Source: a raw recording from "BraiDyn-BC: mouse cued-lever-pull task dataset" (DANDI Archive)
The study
25 mice were imaged over 15 sessions while water-restricted and head-fixed, learning to pull a lever with the right forelimb within 1 s of a tone and hold it for a water drop. The collection was made to relate cortex-wide activity to movement and to behavioural change during learning.

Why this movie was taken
It is one excerpt of many, not chosen for its content, from training day 8 (87 of 211 trials rewarded that session). Awake female VGluT1-Cre::Ai162 mouse VG1-GC#53, 120 days old; GCaMP6s in excitatory neurons, dorsal cortex through intact skull; population signal, not single cells. Olfactory bulbs top, visual cortex bottom, left hemisphere left. Left panel: blue-excited fluorescence, fixed contrast. Right: blue minus violet dF/F against each pixel's 25th percentile in the clip, -5.8% (black) to +30.2% (white); some blood-flow signal may remain on vessels. 199 frames, 0 to 59.4 s, about 0.3 s apart (9 raw frames averaged), so faster events are blurred. Motion-corrected by the authors; no bleaching correction. Spatial scale not recorded. Tones (0.2 s): 3.8, 9.6, 15.1, 20.8, 26.6, 31.8, 37.7, 43.3, 48.9, 54.3 s. Lever pulled at 27.0 (too short) and 44.3 s; no water or licks. Load-sensor body movement was low until about 26 s, higher to about 48 s, then low.

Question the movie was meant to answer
Does cortical activity change around tones, lever pulls or body movement, and if so where and when?

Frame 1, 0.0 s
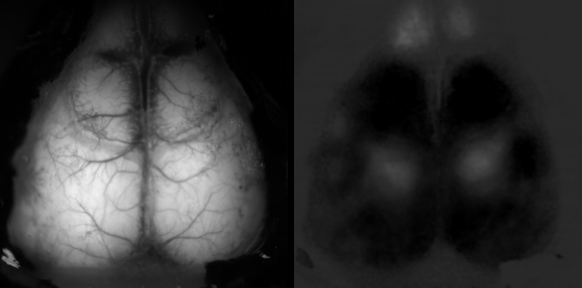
The dorsal cortex of an awake, head-fixed mouse is filmed here through intact skull, with GCaMP6s in VGluT1-expressing excitatory neurons. When these cells fire, calcium enters and the indicator brightens, then decays over roughly a second, so each point sums many cell bodies, dendrites and axons, weighted toward superficial layers. Frontal motor areas lie behind the olfactory bulbs, somatosensory cortex further back and to the side, and visual cortex at the rear; auditory cortex lies near the imaged edge. Callosal and thalamic connections usually keep the hemispheres closely matched. In a trained animal, a tone should engage auditory and then motor circuits to pull the lever with the right forelimb. Left motor cortex might be expected to lead, but bilateral ongoing activity can dominate one-sided signals (PMC6510533), and in a later session of this mouse right-forelimb pulls raised both motor cortices about equally. The clip asks whether tones, pulls or general movement change this activity.

Now, 3.8 s before the first tone and with body movement low, the cortex is unevenly active. Paired central patches, probably trunk or hindlimb somatosensory cortex bordering parietal cortex, sit a few percent above their own low baseline, as do the olfactory bulbs, perhaps with sniffing. Most other cortex is below its baseline, deepest in both frontal areas, along the midline and in a right lateral patch. This near-symmetry without a cue suggests spontaneous, internally generated activity, although residual blood-flow signal could contribute. The raw fluorescence mainly shows indicator, illumination and vessels, so it cannot rank areas by activity.

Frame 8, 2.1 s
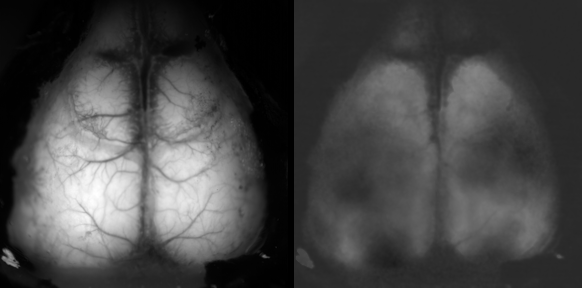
The cortex moves through a sequence of internally generated states, since the first tone is still 1.7 s away and body movement is low. The paired somatosensory-parietal patches peak near 0.3 s and fade. By 0.9 s, lateral visual cortex of both hemispheres has switched on within a single 0.3 s step, reaching roughly 20-25% above baseline and spreading wider on the right, while the medial part of left visual cortex stays low. That burst fades over the next 0.6 s. Frontal motor areas, far below baseline during the burst, climb back gradually, then rise at 1.8 s together with midline retrosplenial cortex, and by 2.1 s most of the dorsal cortex is raised, with central-lateral somatosensory regions lagging.

The bilateral matching fits callosal coupling plus shared thalamic or neuromodulatory drive; a small arousal shift could explain the late, broad rise. An unrecorded visual or whisker event could have started it. Frontal cortex follows posterior cortex while the regions between stay weak, so a smooth travelling wave is not evident. The olfactory bulbs dim meanwhile, so they do not share this cortical rise.

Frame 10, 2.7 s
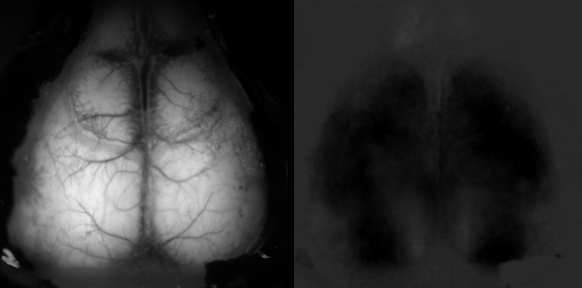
Excitatory activity now drops across nearly the whole dorsal cortex, ending the broad rise seen at 2.1 s, still about 1.1 s before the first tone. Most of the fall comes within 0.3 s. By 2.4 s, lateral somatosensory and part of visual cortex are already below baseline, while frontal motor and far-lateral posterior cortex stay slightly above it. By 2.7 s, frontal cortex has followed, and right lateral somatosensory and both visual areas reach the display floor, so their true minimum is hidden. Paired strips beside the posterior midline, probably retrosplenial and medial parietal cortex, stay closer to baseline, as does the left olfactory bulb.

A fall this fast, given GCaMP6s's slow decay, suggests that firing dropped nearly everywhere together, probably through lost shared thalamic or neuromodulatory drive, or inhibition following the burst. Quietly awake mice often show such slow synchronous swings. Residual blood-flow signal could add to it. The swing sets a large uncued background against which any tone response must be judged.

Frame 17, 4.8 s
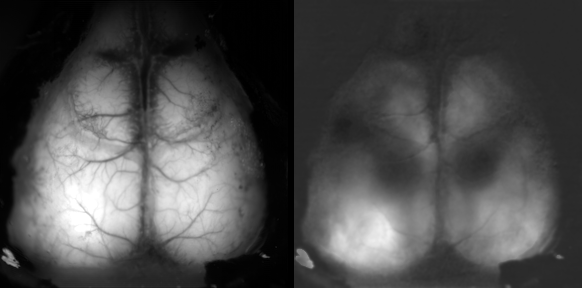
Cortical activity recovers from the front backward, then erupts in visual cortex about a second after the first tone. Both frontal motor areas rebound by 3.0 s, while posterior cortex is still suppressed. The recovery then extends backward, and by 3.6 s the frontal rise is fading as strips along the posterior midline, probably retrosplenial cortex, rise slightly. All of this precedes the tone at 3.8 s, so it belongs to the spontaneous swing.

At 4.2 s no clear new response has appeared. Posterior-lateral cortex brightens by 4.5 s, and by 4.8 s left visual cortex reaches roughly 26-28%, against 16-19% on the right, and brightens in raw fluorescence too. Medial frontal and midline cortex join, while the paired somatosensory patches stay low. The lag, visual location and lack of a pull argue against a simple auditory-to-motor response. A delayed arousal effect of the tone is possible, but visual cortex also burst uncued at 0.9 s, so coincidence remains plausible.

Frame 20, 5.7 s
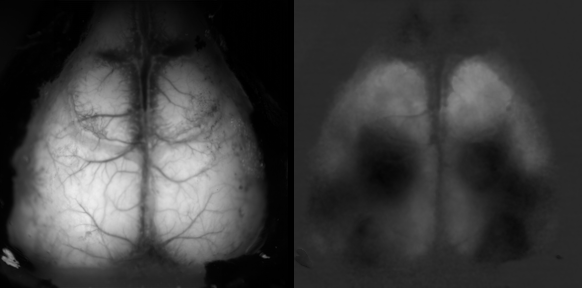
Activity shifts from the back of the cortex to the front as the visual burst collapses. Left visual cortex loses about half its signal by 5.1 s, and by 5.7 s lateral visual areas on both sides are below baseline, lower on the right. Frontal activity is meanwhile redistributed: the medial part dims, the anterolateral edges lead by 5.4 s, and by 5.7 s both frontal motor areas reach roughly 10%. The rise extends down the lateral margins, possibly including orofacial sensorimotor cortex. The paired somatosensory patches sink below baseline, deepest on the left, while retrosplenial strips fade only to slightly above it.

Frontal cortex also rose some 0.9-1.2 s after the uncued visual burst at 0.9 s, so this order looks like a recurring internal sequence, which weakens a tone-specific reading. The rise peaks after the 1 s response window, without a pull or lick, so no executed command accounts for it. Silent motor preparation or small facial movements remain possible; its near-symmetry does not decide, because real right-forelimb pulls in a later session of this mouse were also bilateral. Opposing neighbours argue against a uniform arousal signal; local inhibition or withdrawn thalamic drive probably quiets somatosensory cortex.

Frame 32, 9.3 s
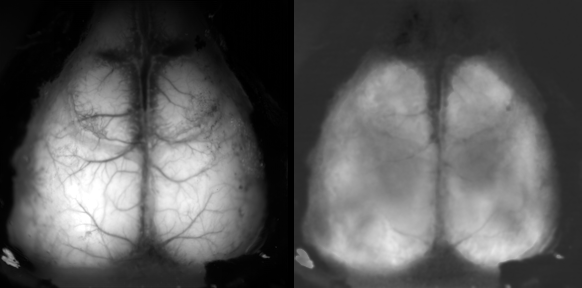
With no tone sounding and body movement low, visual and somatosensory cortex keep switching on and off while frontal cortex stays raised throughout, at roughly 9-18%. Visual cortex is suppressed at 6.0 s, then rises on both sides within 0.3 s, to about 15%, together with medial frontal and retrosplenial cortex, while left somatosensory cortex lags. This falls back by 6.9 s. By 7.5 s visual cortex is again partly below baseline, deepest on the left, while two matched lateral spots, probably face or whisker somatosensory cortex, climb to 17-18% at 7.8 s. Small whisking or mouth movements that the load sensor misses could drive these spots, as could shared thalamic input.

The opposition then weakens: activity is broad and moderate by 8.1 s, dips by 8.7 s with retrosplenial strips standing out, and rises nearly everywhere by 9.3 s. Visual cortex leads at roughly 20%, and the paired somatosensory patches remain relatively weak. Because this large visual rise comes 0.3 s before the second tone, it further weakens a tone-driven reading of the 4.8 s burst. The irregular recurrence suggests spontaneous state switching, and the next tone arrives on an already raised cortex.

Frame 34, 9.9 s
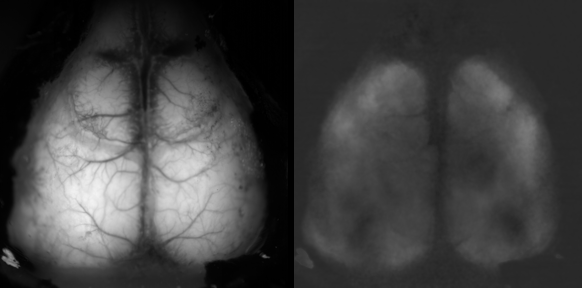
The cortex-wide rise collapses around the second tone (9.6 s), leaving the anterolateral activity pattern seen at 5.7 and 7.5 s. In the 0.3 s that begins with the tone, visual cortex already falls from about 21% to 12%, and left lateral cortex falls too, while right lateral cortex, probably face or whisker somatosensory, holds at about 20%. By 9.9 s most of the cortex has dropped to within a few percent of baseline. Both anterolateral frontal margins and the lateral somatosensory bands stay highest, at roughly 5-10%, and the right central somatosensory patch and paired posterior-lateral spots are lowest.

Visual cortex again peaks before the anterolateral margins stand out, though here they mostly persist while the rest falls. A fall this abrupt at the tone could have been hastened by it, but uncued rises in this mouse collapse equally fast. The right lateral persistence could reflect sound-evoked whisker or face movement, or coincidence. No new frontal rise or pull has appeared, although the response window is still open.

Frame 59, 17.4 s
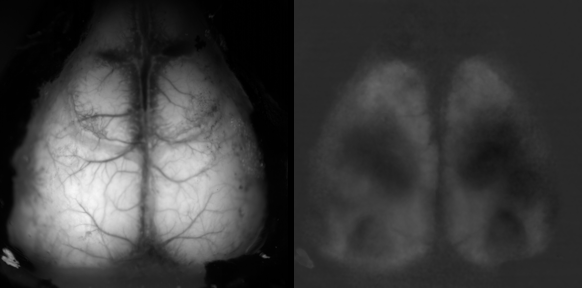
The cortex keeps switching states while the mouse lets the second and third tones pass without a pull. At 10.5 s most of it lies near or below baseline; at 10.8 s, 1.2 s after the second tone and just past its response window, frontal, retrosplenial and visual cortex rise together to roughly 10-15%. At 11.7 s visual and retrosplenial cortex burst to about 15% while anterolateral frontal cortex drops below baseline, and they surge again at 12.3-12.6 s with frontal cortex weakly raised. By 13.5 s oval territories in both posterior hemispheres, probably primary visual cortex, are at the floor while frontal cortex reaches about 9%.

Another broad rise peaks at 14.7 s and is fading when the third tone sounds (15.1 s). At 15.9 s, 0.8 s after the tone and within the response window, activity rises to roughly 10% across nearly the whole cortex, and it is gone by 16.2 s. Arousal by the tone could explain it, but an equally broad, uncued rise came 1.2 s earlier. Lateral somatosensory and visual cortex dip below baseline at 16.5 s, visual and frontal cortex recover together at 16.8 s, and by 17.4 s the central patches lag lowest. Networks thus rise together or apart in no fixed order; shifting thalamocortical drive and local inhibition probably underlie these states.

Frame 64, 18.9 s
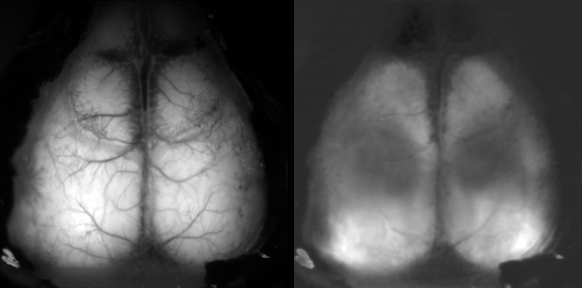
The cortex enters its strongest alternation so far, with visual and frontal networks taking turns within a second, more than 2 s after the third tone and about 2 s before the fourth. Anterolateral frontal and posterior-lateral cortex rise together at 17.7 s, then visual cortex surges on both sides at 18.0 s. By 18.3 s it has lost about half that signal while both anterolateral frontal areas reach the display ceiling, roughly 30% or more. They fade by 18.6 s, and visual cortex bursts again by 18.9 s, near 28% laterally.

Such intense, bilateral frontal activity with no tone, pull or raised body movement argues against reading frontal rises as right-forelimb commands; unrecorded facial or licking-related movement remains possible. The central somatosensory patches stay lowest yet climb from below baseline to several percent above it, so a broad excitability or arousal increase, perhaps with some blood-flow residue, probably underlies the alternation. Left olfactory bulb dips slightly, so the rise is not uniform across the brain surface.

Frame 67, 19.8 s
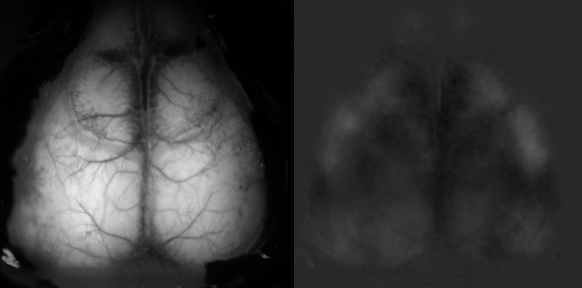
The cortex ends its strong alternation with one more back-to-front handover and then a near-global shutdown, about a second before the fourth tone. By 19.2 s the visual burst has faded, most clearly laterally, while both frontal areas, including their medial parts, rise to roughly 18%. The central somatosensory patches also keep climbing. Everything falls by 19.5 s, and by 19.8 s most cortex sits at or slightly below baseline, with medial frontal and midline cortex lowest.

The anterolateral frontal margins and lateral bands, probably face or whisker somatosensory cortex, hold out at several percent, strongest on the right. This matches the residue left by the 9.9 s collapse, which had a tone nearby; its return without one suggests that pattern needs no tone. Shared excitatory drive was probably withdrawn, while orofacial circuits stayed active, perhaps through small whisker or mouth movements. The olfactory bulbs return from their dip to about baseline as cortex falls, so the shutdown is not a uniform optical change. The fourth tone should meet a quieter cortex unless activity rebounds first.

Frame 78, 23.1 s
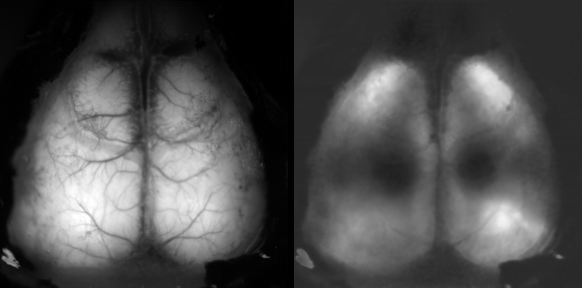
The fourth tone (20.8 s) reaches an already suppressed cortex, and a broad frontal rise follows, but no pull. At 20.4 s medial frontal cortex lies at the floor and lateral posterior cortex below baseline. By 21.0 s this has eased and small posterior-lateral visual spots stand out on both sides; they were already faintly visible before the tone, more clearly on the right. Lateral somatosensory and anterolateral frontal bands strengthen slightly by 21.6 s. At 21.9 s, 1.1 s after the tone and just past the response window, both frontal areas jump from about 3% to roughly 15%, with retrosplenial strips slightly raised, while visual cortex stays low.

This could be delayed arousal or incomplete motor preparation, but its lateness and its resemblance to uncued frontal rises leave spontaneous rebound equally plausible. Activity collapses by 22.5 s, then anterolateral frontal and right visual cortex surge together to roughly 21-25% at 23.1 s, with left visual cortex weaker and the central somatosensory patches near baseline. This co-activation again shows that frontal and visual networks need not alternate; shared excitatory drive probably reaches both while sparing the patches.

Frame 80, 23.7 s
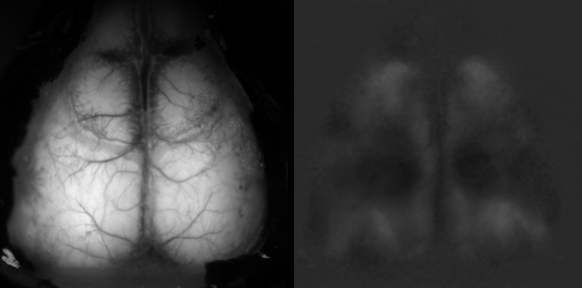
The frontal-visual co-activation ends within about 0.6 s, nearly 3 s after the fourth tone and with body movement still low. By 23.4 s the anterolateral frontal and right visual peaks have roughly halved, while medial frontal cortex and the strips along the midline stay moderately active, so the pattern flattens before it disappears. By 23.7 s both frontal areas and right visual cortex hold only a few percent. Left visual activity survives as a rim around a low oval, probably primary visual cortex, and the central somatosensory patches slip slightly below baseline.

Because distant networks fall together, shared thalamic or neuromodulatory drive was probably withdrawn, perhaps with recruited inhibition. The drop is fast for GCaMP6s, so residual blood-flow signal may exaggerate it. Unlike after the 9.9 and 19.8 s collapses, the lateral face or whisker bands do not stand out, so that residue is not an obligatory end to a shutdown.

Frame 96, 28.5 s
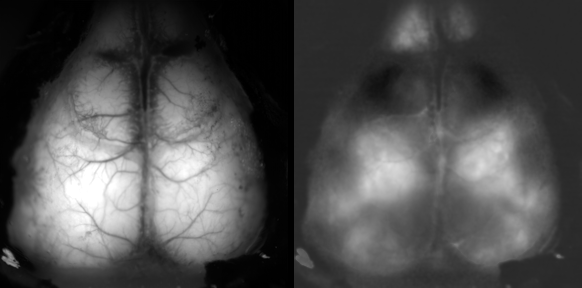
The cortex switches from quiet-state swings to a sustained movement-associated state. First comes one more back-to-front handover without a tone: visual and retrosplenial cortex burst to nearly 20% at 24.0 s with frontal cortex about at baseline, and both anterolateral frontal areas surge to about 23% at 24.6 s. All this collapses by 25.2 s, and by 25.8 s frontal cortex is at the floor, just before raised body movement is recorded. The central somatosensory patches lift from their own low and stand out faintly before the fifth tone (26.6 s).

At the short pull (27.0 s), these patches, probably limb and trunk somatosensory cortex, reach roughly 15-18% on both sides; they pass 20% within 0.6 s and hold near 22% at 28.5 s. Posterior-lateral cortex and the olfactory bulbs rise too, while anterolateral frontal cortex stays below baseline. Left motor cortex does not lead, but pulls in a later session of this mouse were also about equally bilateral, so symmetry cannot separate a right-forelimb command from whole-body movement. Sensory feedback, arousal and perhaps sniffing fit the breadth and duration. In that session anterolateral frontal cortex rose when pulls came with licking; the mouse does not lick here, which may explain its silence. The tone may have contributed. Vessels brighten at 27.0 s, so blood-flow residue adds to the signal, yet the patches strengthen as the vessels fade, favouring a neuronal source.

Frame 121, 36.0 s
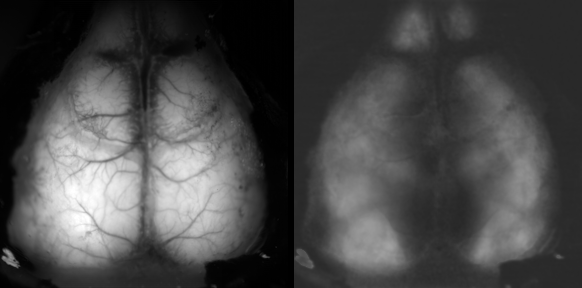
With body movement still raised, the cortex stays active but hands its strongest activity from central limb and trunk somatosensory cortex to more lateral and posterior areas. By 29.1-29.7 s the somatosensory rise has spread sideways on both sides, probably into face and whisker cortex, and by 30.6 s lateral visual cortex is near the display ceiling on the right; the left follows by about 31.5 s. This precedes the sixth tone (31.8 s), so arousal or movement-related gain is likelier than a tone response.

After the tone visual cortex stays strong but no area steps up, somatosensory cortex is already weakening, and no pull follows. Anterolateral frontal cortex returns to baseline near 29 s, then rises between 33.3 and 34.2 s to about 15% on both sides and is fading by 35.1 s; low frontal activity thus marks the beginning of this movement period, not all of it. The central patches fade to several percent despite continued movement, suggesting adaptation or a different movement, perhaps more whisking. Visual cortex dips at 34.5 s and recovers by 36.0 s, more on the left, while retrosplenial cortex stays near baseline, uncoupled from the frontal rise it often joined during quiet.

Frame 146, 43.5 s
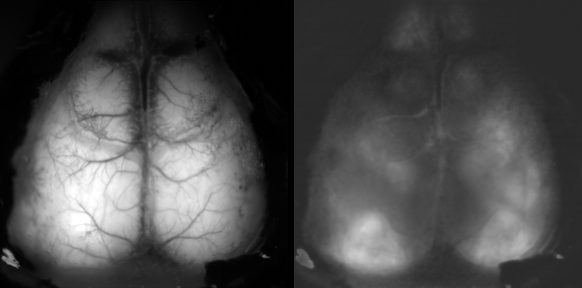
The movement-associated state continues, but excitatory activity still waxes and wanes without following the tones. Visual cortex surges on both sides by 37.2 s and is highest at 37.5 s, to roughly 25%, before the seventh tone (37.7 s); it loses about a third to a half by 38.4 s and then fluctuates. By 41.1 s left visual cortex is near baseline, while right visual cortex and both central somatosensory patches are modestly raised.

By 42.3 s most of the cortex has dropped toward baseline, and lateral bands, probably face sensorimotor cortex, fall below it, while anterolateral frontal cortex stays about at baseline. The olfactory bulbs stay raised, perhaps with sniffing, so this is not a brain-wide loss. The right central patch, lateral posterior spots and visual cortex also persist weakly.

Activity rises again in the 0.3 s containing the eighth tone (43.3 s), and by 43.5 s visual cortex is strongly active, with right lateral and both central somatosensory areas. The tone may contribute, but the two start too close together to separate, and earlier tones gave no such rise. Brightened vessels suggest blood-flow residue. Motor cortex is only weakly raised 0.8 s before the pull, slightly more on the right.

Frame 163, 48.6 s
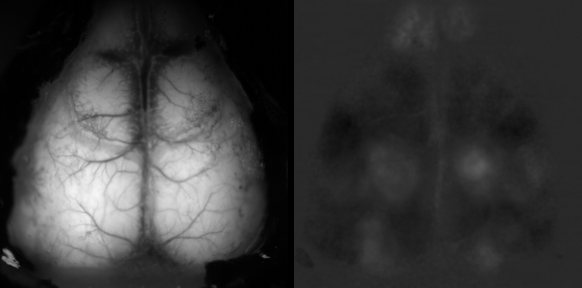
The second pull (44.3 s), 1.0 s after a tone scored as missed, falls within a broad posterior activation that began earlier, and the cortex then narrows to limb and trunk somatosensory areas before quieting as body movement ends near 48 s. Left visual cortex nears the display ceiling at 44.1 s, and by 44.4 s the right central somatosensory patch reaches roughly 22-25%, with lateral cortex also raised. Left motor cortex does not stand out, and the stronger right patch is ipsilateral to the pulling limb. Whole-body or postural feedback plus arousal is likely, but a forelimb command is not excluded, because pulls in a later session of this mouse were bilateral too.

Visual cortex loses about half its signal by 45.3 s. Both central patches halve by 46.2 s, rebound near 47.1 s and fade by 48.6 s, suggesting repeated limb or trunk input while the animal moves. The olfactory bulbs peak around 45.0-45.9 s, perhaps with sniffing. Anterolateral frontal cortex falls below baseline only after the pull and is lowest near 47.4-47.7 s, while the patches are active; local inhibition or reduced thalamic drive could maintain it.

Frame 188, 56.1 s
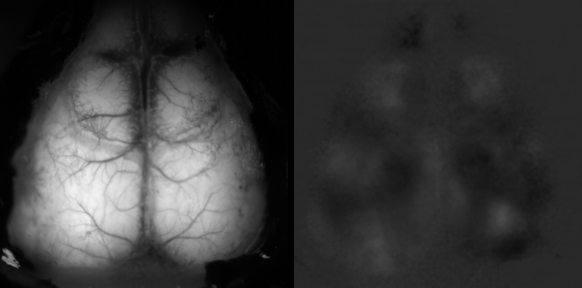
As the body quiets, the cortex releases its movement-associated pattern and shifts to a frontal and lateral one. Frontal cortex has returned to baseline by 48.9 s, as the ninth tone sounds. At 49.8 s visual cortex lies below baseline on both sides and the right central patch lingers, without a clear motor response.

From 50.1 s, 1.2 s after the tone, anterolateral frontal cortex rises, followed by lateral bands, probably face and whisker somatosensory cortex. Frontal cortex peaks at roughly 17% at 51.9 s; the lateral bands are stronger on the left. After a dip it returns to about 14% at 53.7-54.0 s, when retrosplenial strips join. The olfactory bulbs rise too, so they do not need the body movement I linked them to. Whisking and sniffing that the load sensor misses could drive this, with shared thalamic input.

The pattern is already weakening when the tenth tone sounds (54.3 s) and has faded by 54.9 s. By 56.1 s the central patches are slightly below baseline and right posterior-lateral visual cortex stands out, without a pull. Visual cortex has barely fluctuated since movement ended, so the large rapid swings of the first 25 s have not resumed although the body has been still for about 8 s.

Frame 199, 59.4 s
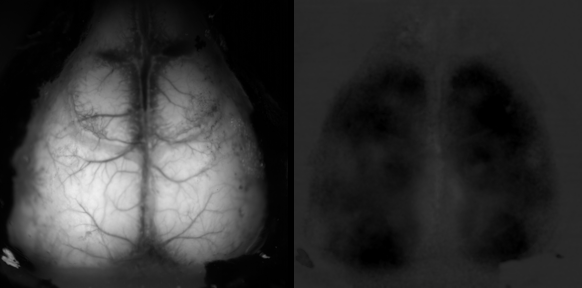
The cortex ends the clip with another front-to-back handover, without a tone, pull or raised body movement. Both anterolateral frontal areas surge from near baseline to about 25% at 56.4 s, 2.1 s after the tenth tone, and to the display ceiling at 56.7 s. By 57.3 s activity has shrunk to these areas and the lateral margins, and only a faint margin residue remains at 57.6 s, as most cortex falls below baseline. At 58.2 s frontal and somatosensory cortex lie near the floor while visual cortex rises, peaking near 15% at 58.5 s, wider on the right. Retrosplenial strips join by 58.8 s, and by 59.4 s visual cortex is suppressed too. Shifting thalamocortical drive and local inhibition probably underlie this, as in earlier quiet periods.

Across the clip, body movement gives the clearest change: sustained limb-trunk somatosensory and visual activity with intermittently low frontal cortex, and much smaller rapid swings in frontal and retrosplenial cortex than during early quiet. Other recordings likewise show large slow cortical fluctuations giving way to smaller ones when animals become active (PMC6331430). Tones evoke no consistent response, and the two pulls cannot be separated from movement. One movement period cannot establish a rule.

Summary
Excitatory neurons across the dorsal cortex worked as shared, mostly bilateral networks, probably coordinated by callosal connections, thalamic drive and arousal. During quiet (0-26 s), activity swung widely within fractions of a second without needing a cue. Visual cortex burst repeatedly, for example at 0.9, 4.8, 9.3, 11.7, 18.0, 18.9 and 24.0 s. Some bursts handed over to anterolateral frontal cortex (4.8 to 5.7, 18.0 to 18.3, 24.0 to 24.6 s), but elsewhere the two rose together (9.3, 10.8, 15.9, 23.1 s). Near-global drops at 2.7 and 19.8 s probably reflect lost shared drive or recruited inhibition.

As body movement rose, probable limb and trunk somatosensory cortex strengthened to over 20% (27-28.5 s). Activity then spread to lateral and visual cortex (29-37.5 s) and kept fluctuating, but the large rapid swings of frontal and retrosplenial cortex shrank to about a quarter. Anterolateral frontal cortex was low before and early in movement and again after the second pull. The central patches weakened and rebounded until about 48 s. Afterwards frontal and lateral cortex rose slowly (peak 51.9 s), and a large rapid frontal surge returned only at 56.4-56.7 s, followed by visual cortex at 58.5 s. Residual blood-flow signal may contribute throughout.

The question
The movie answers this partly. Cortical activity changed most clearly with body movement: both central somatosensory patches rose from about 26.7 s, followed by lateral and visual cortex, and their signal tracked the load sensor closely (correlation about 0.9 over 2 s bins). Pulls in a later session of this mouse also raised these patches on both sides. Here there is one movement period, and similar areas also rose during quiet.

Tones evoked no consistent response: averaged over all ten, no area changed in the first 1.8 s beyond what random times gave, although ten tones on such large swings could hide a small response. Rises at 15.9 s (0.8 s after the third tone) and 21.9 s (1.1 s after the fourth) are candidates, but both resemble uncued rises. The pulls (27.0, 44.3 s) overlapped movement. Left motor cortex did not lead at either, yet this does not exclude a forelimb command, because pulls in the later session were bilateral too.

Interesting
First, large rapid swings dominated early quiet, shrank during movement and did not return for about 8 s after it. Other work links such a change to the shift from quiet to active states (PMC6331430), so lingering arousal could delay the return. The change is clear in this clip; its cause is not. Pupil and face video over many bouts would test it. The briefest, strongest frontal surges (18.3, 24.6, 56.7 s) also deserve electrophysiology, because large synchronous epileptiform events occur in some GCaMP6 lines (PMC5604087); nothing here shows that these are such events.

Second, raised central patches and olfactory bulbs with low frontal cortex appeared both at 0.0 s, with little body movement, and at 28.5 s, during movement; frontal cortex was already low at 25.5 s, before movement was recorded. This pattern may be an internal state that precedes or permits movement, or an aftermath of movement before the clip. The resemblance is clear; the meaning is uncertain. Many movement onsets and matched quiet periods should be compared.

Third, the olfactory bulbs stayed raised at 42.3 s while most cortex dropped, and dimmed during the cortical rise at 2.1 s. Sniffing could drive them separately. Confidence is moderate for the uncoupling and low for sniffing; blood flow could contribute. Respiration recording with a calcium-insensitive control would test it.

